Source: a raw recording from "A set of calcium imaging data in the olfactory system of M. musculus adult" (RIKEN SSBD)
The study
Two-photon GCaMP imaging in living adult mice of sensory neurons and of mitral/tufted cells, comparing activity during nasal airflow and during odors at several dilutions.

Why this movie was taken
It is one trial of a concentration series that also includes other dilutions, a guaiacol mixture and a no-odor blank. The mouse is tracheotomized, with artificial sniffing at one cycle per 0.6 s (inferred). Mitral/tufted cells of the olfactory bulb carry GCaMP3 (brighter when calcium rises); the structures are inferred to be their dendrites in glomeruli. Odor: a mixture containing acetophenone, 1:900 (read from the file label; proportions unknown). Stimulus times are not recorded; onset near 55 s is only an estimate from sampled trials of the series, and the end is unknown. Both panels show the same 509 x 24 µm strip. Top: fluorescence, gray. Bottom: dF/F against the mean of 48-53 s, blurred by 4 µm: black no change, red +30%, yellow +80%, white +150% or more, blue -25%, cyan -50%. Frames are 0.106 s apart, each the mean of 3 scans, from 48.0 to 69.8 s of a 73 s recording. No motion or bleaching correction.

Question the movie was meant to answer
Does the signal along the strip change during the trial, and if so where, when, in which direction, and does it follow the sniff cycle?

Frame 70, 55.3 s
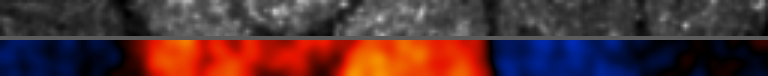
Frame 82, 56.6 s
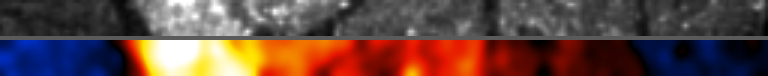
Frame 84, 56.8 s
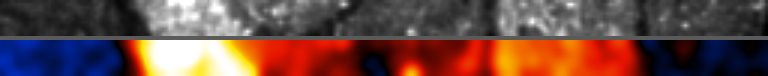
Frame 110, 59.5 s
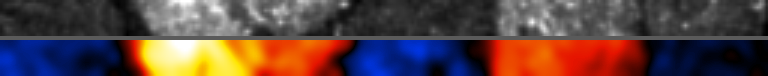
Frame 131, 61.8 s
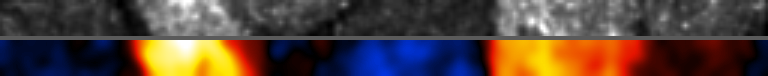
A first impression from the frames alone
A glomerulus held low during odor becomes raised after the probable odor end, with about twice its resting sniff swing. Seen: calcium sits about 10-13% low with its cycle nearly gone during most of the response, lifts from 61.4 s, passes its mean near 62 s, and then cycles between about +5-14% and +20-30% until the movie ends, with a peak of about +28% still present at 69.3 s. It does not decline while the main odor responses fade. Inference: release from inhibition with rebound, returning sensory input, or a lasting gain increase in its airflow response could do this. A persistent gain change is more surprising than a brief offset rebound because it lasts at least seven seconds.

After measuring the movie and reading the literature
Odor-silenced glomerulus overshoots when the odor probably ends
In one mouse, a patch of smell circuit that went quiet during odor in 4 of 4 odor trials came back brighter than before, with a larger breathing rhythm, for the several seconds left in each recording; the larger rhythm is roughly what the higher overall level predicts, so a separate change in sensitivity is not needed.

The tests that would show a cause cannot be run here: no terminal imaging, no odor or airflow record, no repeats, and no frames after 69.8 s. What follows is about one glomerulus in one mouse.

In 4 of 4 odor trials the glomerulus at the left end of the strip goes quiet during odor and later rises above its starting level. In the 1:900 trial it sits 10.1% low with the sniff swing cut from 7.6% to 2.5%, crosses its starting level at 61.86 s, and then holds at +15.4% with a 14.7% swing until the last frame. The first reader's description is right. Motion, saturation and repeated frames do not explain it, and neighbour D stays low at 62.6-65 s in 4 of 4 trials, against a strip-wide cause.

The fall comes at odor onset and reaches -9 to -10% at all three dilutions and for guaiacol. The rise comes near 61.8 s in 3 of 4 trials; at 1:100 it is slower. The blank has no suppression and no comparable step, but it counts against part of the claim: the same glomerulus drifts up to +5.5% by 67-69.9 s, leaving an excess of 11.7 points at 1:900 but only 2.7 to 5.3 in the other three. Slow drift or trace odor may supply much of their late rise.

Is the larger swing a gain change? It need not be a separate event. Swing follows level (r=0.89, 180 cycles), and lines fitted to pre and during windows of other movies predict the post-odor swing to within 1.8 points, though two trials miss by more than their scatter. At matched level the swing is equal before and after. Three other glomeruli show similar coupling, so it may be general to the circuit or the indicator. The phase ends within 22° of rest in 4 of 4 trials, while B stays shifted by about 150° in 2. One airflow-locked drive turned down and then up is the simplest reading, but it is inferred.

The site is open. Odor may inhibit the sensory neurons, as reduced glutamate under suppressed output suggests (PMC8059884), or inhibition within the bulb may be released. Residual odor is weaker but not excluded.

The nearest paper opened reports rebound in 4 of 7 odor-inhibited neurons around glomeruli (PMC3578271). What is left as new is the several-second duration, the level-coupled swing and the kept phase in an M/T-labelled glomerulus. The probable source paper could not be read and may already show this. Terminal imaging and longer, repeated trials with interleaved blanks would decide.

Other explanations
1. Return with overshoot of sensory input. For: PMC8059884 finds that suppressed M/T calcium often comes with reduced glutamate input. Against: no terminals imaged here. About 40% as the site.
2. Release of inhibition within the bulb, with rebound. For: onset together with strong excitation of B and D. Against: release comes while B is still bright at 1:900 and 1:2700. About 30% as the site.
3. Low residual odor excites A. For: B, E and F change slowly after offset, the overshoot is later at 1:100, and the blank may carry traces of odor. Against: A's phase returns to its resting value while B's stays shifted in 2 of 4, and 1:2700 still suppresses A fully. About 20%.
4. Indicator nonlinearity enlarges swing as calcium rises. For: the level-swing coupling is shared by C, D and F. It can explain the larger swing but not the raised level. Not excluded.
5. Slow spontaneous drift. For: the blank reaches +5.5% by 67-69.9 s, half or more of the late level in guaiacol, 1:100 and 1:2700. Against: no comparable step at 61.8 s in the blank. It probably contributes late; as the whole cause about 10%.
6. Motion, focus, bleaching or whole-strip flow change: very unlikely. A nasal flow change affecting only some glomeruli cannot be tested.

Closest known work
Nearest: PMC3578271 (opened, passages): juxtaglomerular neurons inhibited by odor resumed firing at its end, and 4 of 7 rebounded above the prestimulus rate; 2% of responding glomerular regions had OFF responses. Same: suppression then overshoot at odor end. Left as new: overshoot in an M/T-labelled glomerulus lasting to the end of the excerpt, with sniff swing rising with level and resting phase kept.
PMC8059884 (opened, passages): M/T suppressive calcium responses often come with reduced glutamate input. Same: M/T suppression, with an input explanation. Differs: no post-odor overshoot in the passages read.
PMC8127944 (opened, passages): includes 1 s after the plume because inhibition can cause rebound in tufted cells. Differs: shorter window, no level-swing analysis.
PMC11908152 (opened, passages): suppressed and non-monotonic M/T glomeruli; no offset passage matched.
PMC6397952 (opened, passages): M/T cells respond to odor decrements. Differs: spikes per sniff, not a multi-second overshoot.
PMC4585128 (opened, passages): responses decrease after 30 s odor; opposite sign.
PMC7335155, PMC4219419 and PMC10957668 (opened, no matching passage).

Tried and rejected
Separate gain change: not needed, since post-odor swing is near the level-swing line and equal at matched level. Pure multiplicative scaling: not shown; floor-based level ratios (2.8, 2.1, 1.8, 1.9) match swing ratios (1.8-1.9) in 3 of 4 trials but not in the main movie. Resting cycles alone couple only weakly (r=0.36). Motion and brightness artefacts: rejected. Strip-wide change: rejected by D at 62.6-65 s in 4 of 4 odor trials. The first colour inversion overstated negative values by about a quarter; corrected in a check. Not possible here: decay after 69.8 s, repeats of one condition, sensory terminals, odor concentration or airflow at the nose.

